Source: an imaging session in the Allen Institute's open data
# Inhibitory neurons of visual cortex that surge when the flashing stops

For an hour, a mouse watched stripes flash on a screen while 577 inhibitory neurons in its primary visual cortex were imaged. The strongest thing those neurons did came afterwards. When the flashes ended, about half of them surged within a second or two and stayed high until the recording stopped. A small, deeper group, which had answered the flashes vigorously, fell at the same moment.

The session held other surprises. Two gratings of identical orientation drove the population very differently, and the difference formed a map across the cortex. The cells became active before the mouse began to run and dipped when it drank. In the second half hour the deep cells doubled in brightness, for reasons that may lie in the optics more than in the circuit.

## The circuit and the experiment

Other work divides cortical inhibitory neurons into a few families. Parvalbumin (PV) cells inhibit the cell bodies of excitatory neurons, and somatostatin (SST) cells inhibit their dendrites. VIP cells, concentrated in the upper layers, inhibit SST cells and are inhibited by them in return. Layer 1 contains further types, including neurogliaform cells. In this mouse the calcium indicator jGCaMP8s was targeted to all inhibitory neurons, so the families were seen together but without labels. Every family name attached to a group below is a guess.

The cells lay in eight planes, 48 to 317 µm deep, under one 400 µm square of cortex. Each was sampled about nine times a second. Cells stacked above one another were hardly more alike than other neighbours, so double counting is negligible. Activity is given as a percentage change in fluorescence, after removing the estimated glow of the surrounding axons and dendrites, the neuropil.

The mouse, a male nearly four months old, was at an early stage of learning a change-detection task, the stage in which gratings are flashed. A static grating appeared for 250 ms every 750 ms and repeated until it was replaced by one at right angles. Licking at that change earned water, and 15 changes brought a free reward. About 20 seconds without flashes, presumably a grey screen, preceded and followed the task.

The mouse ran for 84% of the session and worked in two spells. In minutes 0–13 and 21–36 it detected 73 of 95 changes, licking about half a second after each. Its licks to unchanged flashes fell from 25% in the first spell to 7% in the second. Between the spells it detected 1 change of 32, and after minute 36 only 13 of 133.

## Half the cells rise when the flashes end

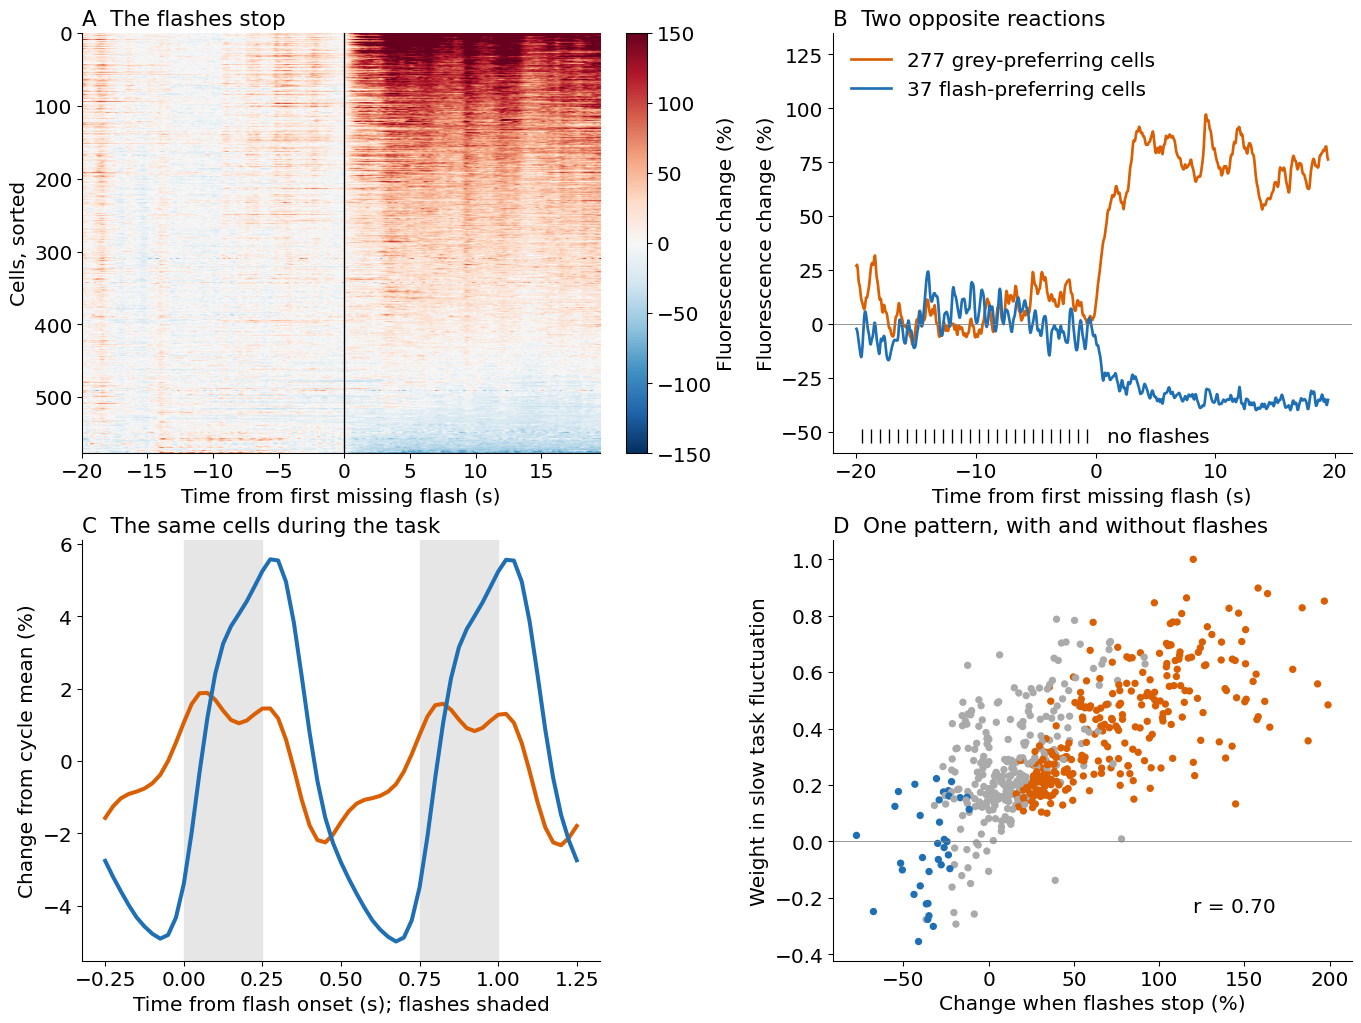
After the last flash, 277 cells (48%) rose by more than almost any fluctuation they had shown during the task. Their median rise over the preceding minute was 69%. These grey-preferring cells reached half their new level 0.65 s after the next flash was due, and had hardly declined by the end of the recording. The whole population rose 40%, whereas the largest comparable rise within the task was 27%. Eighty-two cells more than doubled their signal, and 79 of these lay at 205 µm or shallower.

Thirty-seven cells did the opposite, falling by a median of 31%. That size is uncertain, because the fall was only about 5% before the brightening neuropil around them was subtracted. Thirty of these flash-preferring cells lay at 205 µm or deeper, and none was among the 121 cells of the top two planes. During the task, each flash had raised them by about 10%, against 1% for the grey-preferring cells. Four in five grey-preferring cells instead crept upward during the gap between flashes (panel C).

The ending happened only once, and what the screen then showed was not recorded, but the beginning provides a check. Before the task started, 81% of the grey-preferring cells were more active than in the first minute of flashes, typically by 22%. Of the 37 flash-preferring cells, 35 were less active. Across all cells, the effects at the two ends of the hour correlated at 0.70. Running does not explain the final surge, since the mouse averaged 17 cm/s both before and after. Nor does the neuropil, which brightened less than half as much as the rising cell bodies.

Other work suggests a mechanism. High-contrast gratings suppress VIP cells and drive SST cells (Millman and colleagues, eLife 2020). In later stages of this task, VIP cells ramp up between familiar images and climb further when one is omitted (Garrett and colleagues, eLife 2020). The likely reading is that each flash renews an inhibition, perhaps from SST cells, and that half a second is too short for its targets to recover. The gap between flashes is then far from a resting state. Two things are notable here: the pattern is already present during grating training, and it involves so many cells that it probably extends beyond the VIP family. Because the same cells were high before the first flash, violated expectation cannot be the whole cause. It may explain why the final surge was larger, but so could the mouse's changed state after an hour.

## The same pattern comes and goes during the task

The grey-preferring cells also swelled and subsided together while the flashes continued, wandering from about 14% below to 21% above their usual level. Most other cells followed more weakly. This shared fluctuation had a time scale of about 9 s. Running, licking and the identity of the grating explained only about a sixth of it. Of the flash-to-flash variation left unexplained by those factors, it accounted for 34%, and the next strongest pattern for 5%.

A cell's part in this fluctuation predicted how far it would rise when the flashes ended (correlation 0.70, panel D). The prediction was equally good from the first half hour alone. Removing the stimulus therefore pushed the circuit far along a path it already travelled by itself. Arousal is a plausible driver of the slow swings, but no pupil measurement was available to test it.

If the two groups simply inhibited each other, one should fall whenever the other rises. The evidence for that is weak. Their slow fluctuations correlated at −0.30 during the first 36 minutes and slightly positively afterwards, and even the early opposition appeared only once neuropil glow was removed. Shared input could be masking mutual inhibition, but this session does not demonstrate it.

## Two gratings of one orientation draw a map

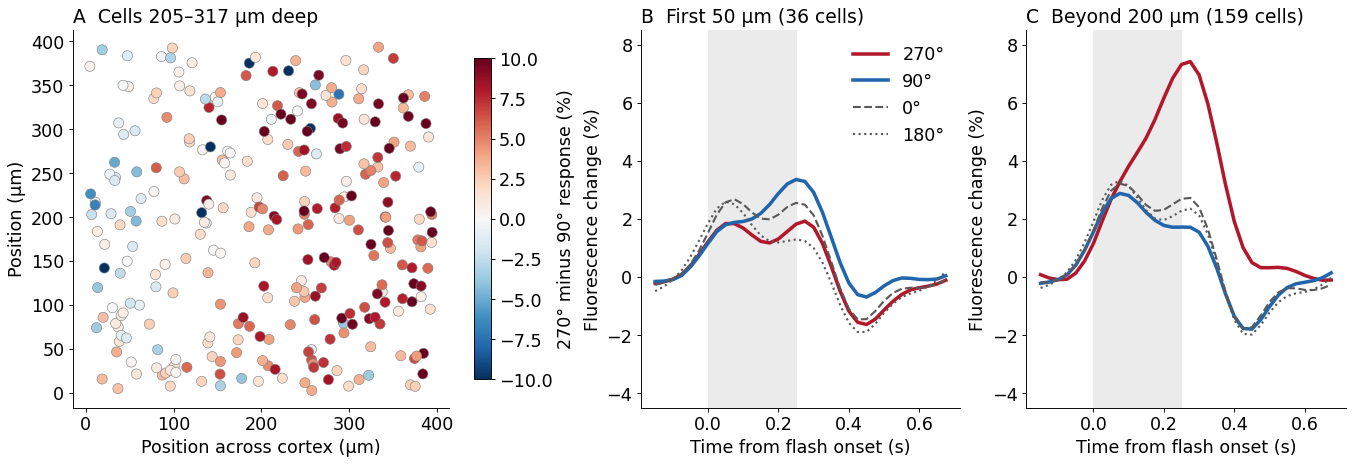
The four gratings were set at 0°, 90°, 180° and 270°. Turning a static grating through half a circle preserves its orientation and can only shift the positions of its light and dark bars. A cell that cared only about orientation would treat 90° and 270° alike.

Yet 389 cells (67%) distinguished them, where shuffled labels gave fewer than one. The split was lopsided: 341 preferred 270° and 48 preferred 90°. From a single held-out flash, the population identified which of the two had appeared with 96% accuracy, as well as it identified orientation itself (93%). The other pair, 0° and 180°, was distinguished by only 98 cells, with 75% accuracy.

Preference depended on where a cell sat. In the four deeper planes, 148 of the 159 cells in one half of the field favoured 270°, responding by 6.3% on average against 0.9% for 90° (panel C). At the opposite edge the bias was gone, and only 16 of 36 did so (panel B). The gradient ran the same way in all eight planes and in both halves of the session, and it persisted when the mouse stood still. The neuropil showed it even more clearly. Subtracting the neuropil in full halved the 270° response, but left about 300 cells distinguishing the pair and only weakened the correlation with position, from 0.59 to 0.44.

The difference also took time to develop. All four gratings produced a similar first bump, which slow sampling smears to just before the flash, and the 270° response pulled away after about 100 ms.

The probable cause is the cortical map of visual space. In the published version of this task each bar is about 12° wide, so a small patch of cortex may look mostly at one bar or one edge. PV cells connect densely with nearby excitatory neurons and are often thought to pool their activity, although the connection strengths are selective (Znamenskiy and colleagues, Neuron 2024). Pooling would average away orientation preferences, which differ between neighbours, while keeping position in visual space, which neighbours share. Receptive fields and bar positions were not measured, so this remains an inference.

The mouse may not have treated the gratings as equivalent either. While working, it detected only 10 of 23 changes away from the 90° grating, against 63 of 72 changes away from the others.

## The cells lead the start of running

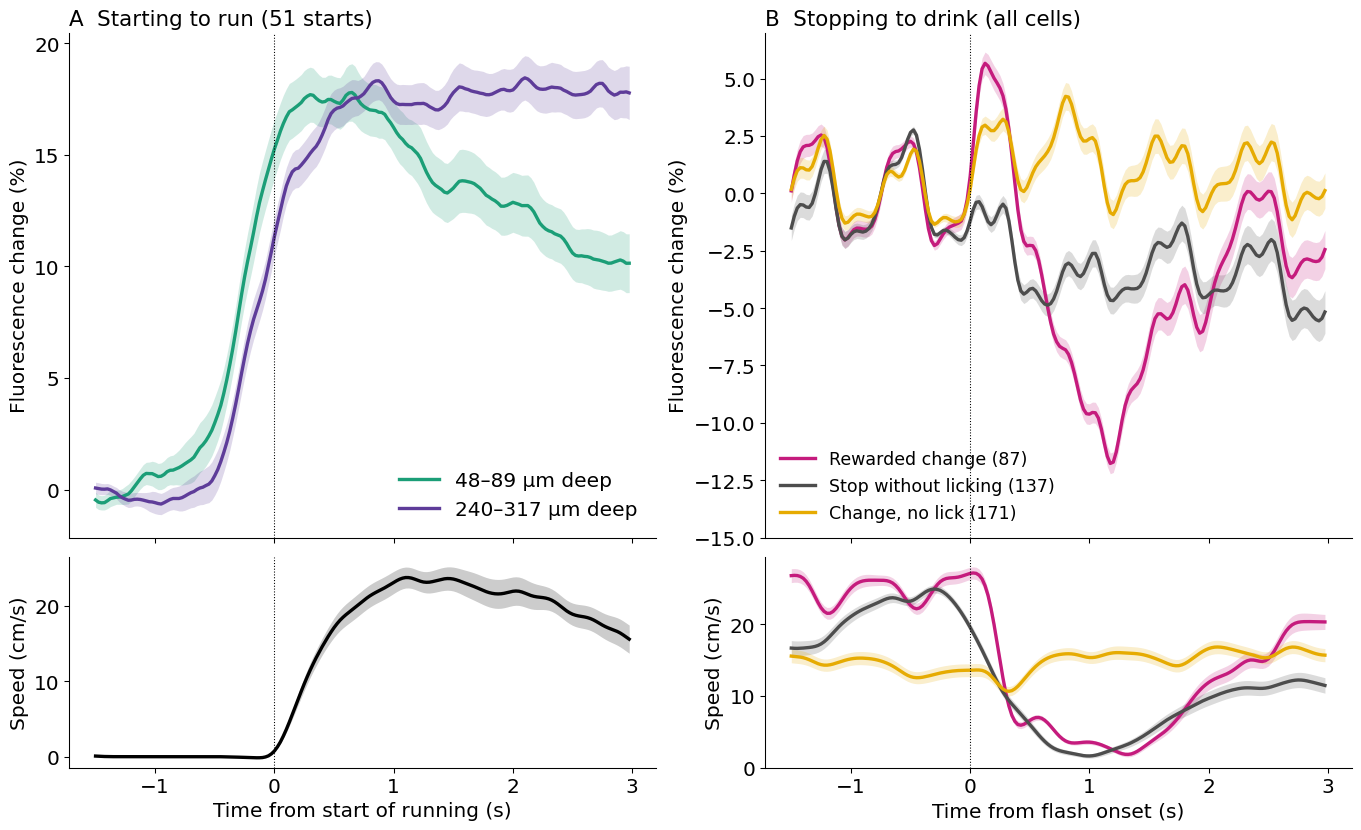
The mouse started running from a clear rest 51 times, nearly all late in the session. The population began to rise about 0.4 s before running began (95% interval, 0.33–0.53 s) and had completed roughly 70% of its rise by then. In the last third of a second before the start, 462 cells were already elevated and only 4 were reduced. A shift of the focal plane would be expected to brighten some cells and dim others.

Depth mattered in two ways. Cells in the top two planes rose about 0.15 s earlier than those in the bottom three, and then sagged. The deep cells held their level. During sustained running, the median elevation over rest grew steadily with depth, from 2% at 48 µm to 24% at 317 µm. Twenty-five cells, 18 of them in the top three planes, marked the start almost exclusively. On held-out starts, cells of this kind rose by 23% and were back to 5% about two seconds later. The top of the cortex thus emphasised the transition, and the deeper cells the continuing state.

Grey-preferring and flash-preferring cells gained about equally from running, by 10–15%. This agrees with the report that running excites VIP, SST and PV cells alike during visual stimulation (Pakan and colleagues, eLife 2016). The early start suggests input related to arousal or motor preparation, perhaps arriving in layer 1. Posture may contribute, since the wheel rocked back by about a millimetre before more than a third of starts, but the cells led by 0.4 s even when it stayed still. Acetylcholine is the usual candidate, but one study found that cholinergic axons in visual cortex lag the onset of running by almost half a second (Yogesh and Keller, eLife 2024).

## The change signal outlasts the will to lick

A changed grating evoked nearly twice the early response of the same grating repeated, 4.6% against 2.5%. It enhanced 337 cells and reduced 29. The simplest mechanism is that a new grating recruits inputs that repetition has not adapted.

The extra response was 2.8 percentage points on changes detected during the working spells, and still 2.3 points on the 120 changes ignored after minute 36. The mouse's legs registered those ignored changes too. When it was running, it braked by 10 cm/s at a change, against 3 cm/s at a repeat. The late misses therefore look like a loss of motivation with vision intact. By the end the mouse left three of its last four free rewards unlicked for at least three seconds.

Earlier misses were different. The extra response was only about 1 point on the 31 changes ignored between the spells, so the two lapses may not have been the same state. It was near zero on the 22 misses within the working spells, although their difference from detected changes was no longer reliable once running speed and grating identity were allowed for.

The cells gave little warning of mistakes. With slow drift removed, activity in the half second before a flash did not predict 182 mistaken licks, scoring 0.48 on a scale where 0.5 is chance. Elapsed time alone scored 0.73, because such licks grew rarer as the session went on.

## Drinking quiets nearly the whole population

After a detected change the mouse stopped and drank, and 509 cells (88%) dipped while only 8 rose. The population fell by 9% on average, reaching its lowest point 1.2 s after the change (panel B above). Changes that drew no lick produced no dip.

Part of this is the loss of running. The cells most excited by running dipped most (correlation 0.70), and similar stops without licking lowered the population by 3.7%. That leaves more than half of the dip unexplained, although the 13 rewards earned after minute 36 gave a dip of only 4%. Unrewarded licks that came with a stop also gave about 4%, but there were only a dozen or so, too few to separate the water from the act of licking. A reasonable guess is that turning to drink withdraws the drive that accompanies running more completely than an idle pause does.

Reward activates most VIP cells across the cortex in mice learning an auditory task, though more slowly in visual cortex than elsewhere (Szadai and colleagues, eLife 2022). No widespread, prompt activation appeared here. Sixty-nine mostly superficial cells did rise 1.5–3 s after the change, which could be that slow response. But this was also when the mouse set off again, and they included 15 of the 25 cells that marked running starts, so it may instead be a movement signal.

## Three cells that went their own way

One cell at 205 µm behaved like a conventional orientation detector. It responded by 32% and 28% to the 90° and 270° gratings, and by 16% and 11% to the other pair. It largely ignored the distinction that divided most of the population, and it lost 78% of its signal when the flashes stopped. A cell at 240 µm was the converse: the 270° grating raised it by 8%, while each of the other three lowered it by 4–7%.

A third cell, at 174 µm, had little relation to steady running but fell on 86 of the 87 rewarded changes. Its drop averaged 28% over a period in which the typical cell lost 5%. It also fell with mistaken licks, so it may be inhibited by a signal tied to the response itself. Such cells suggest that some inhibitory neurons receive quite selective input alongside the broadly shared drive.

## Deep cells double in brightness, for an unknown reason

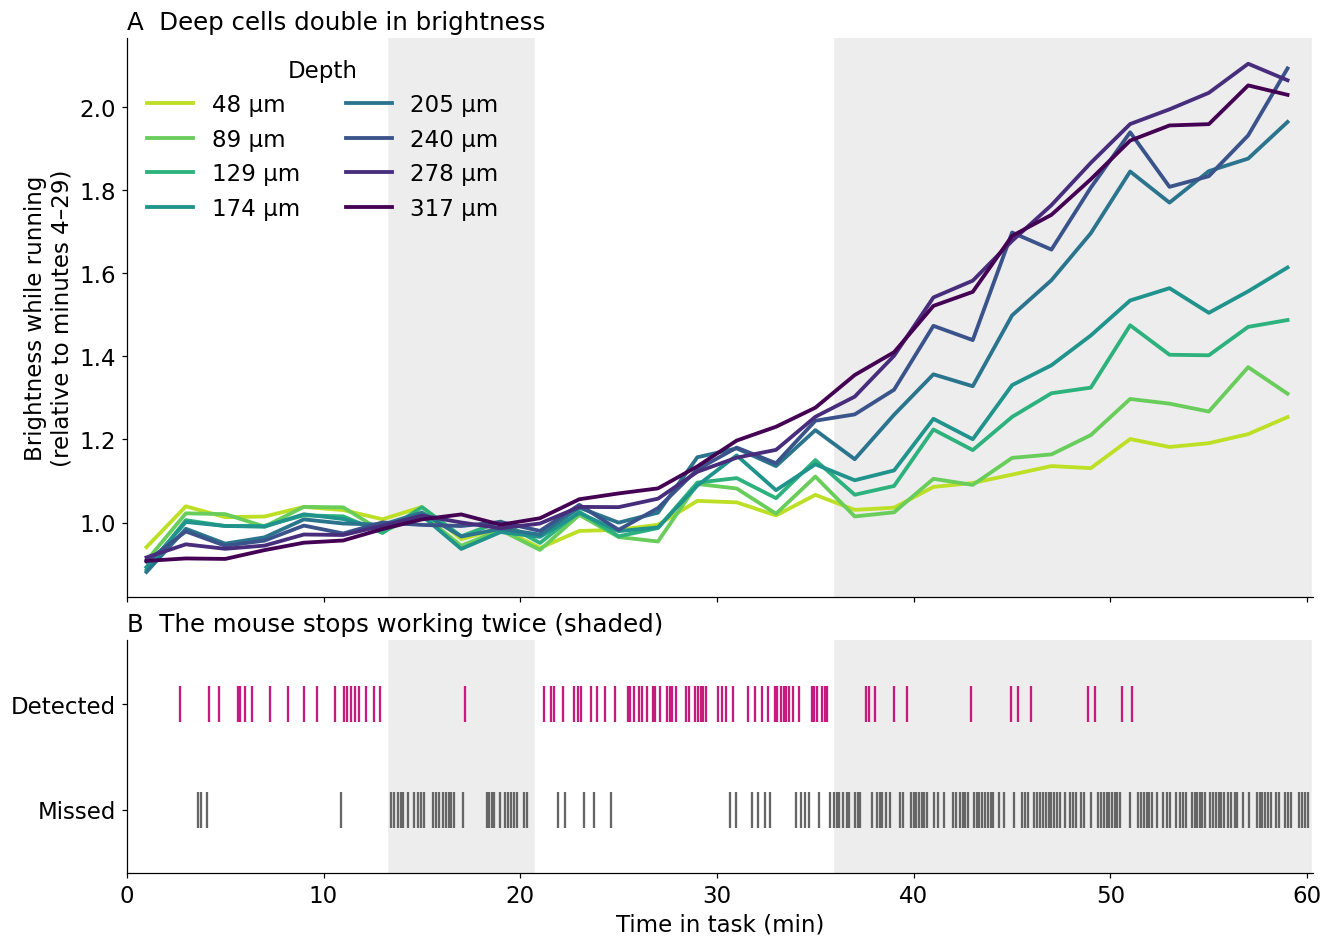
Brightness changed little for about 28 minutes and then climbed for the rest of the hour. In the last 11 minutes, the median cell at 240–317 µm was 2.0 times as bright as it had been early on, at matched running speed. At 48 µm the factor was only 1.2. The deep cells varied widely, with the central 80% ranging from 1.3 to 2.8. The effects described above are measured against nearby moments, so they do not rest on this climb.

It is tempting to see mounting inhibition switching off a sated mouse, but the timing argues against a simple link. The deep cells hardly brightened during the first lapse, when the mouse ignored 31 of 32 changes. They had already brightened by 19% in the last six minutes of the second working spell. The measured drift in focus, at most 4.5 µm, also seems too small to brighten nearly every deep cell.

In absolute terms, the swing in fluorescence with each flash grew in step with the baseline, 2.0-fold in the deep cells and 1.2-fold in the top two planes. The neuropil brightened as well, and deep grey-preferring and flash-preferring cells brightened alike. That is what better light transmission would produce. The four deep planes were probably served by a different laser beam from the four shallow ones, but the depth gradient existed within the shallow set alone, so a change in one beam is not enough. A change in the tissue, which light must cross further to reach deeper cells, would fit better.

An optical change is therefore the simpler reading, although the wide spread among cells leaves room for a real rise in firing or resting calcium. The mouse had received nearly 0.8 ml of water by minute 36, so rehydration is one guess, and prolonged laser exposure is another. A second fluorescent marker that is insensitive to calcium would separate the optical part from the cellular one.

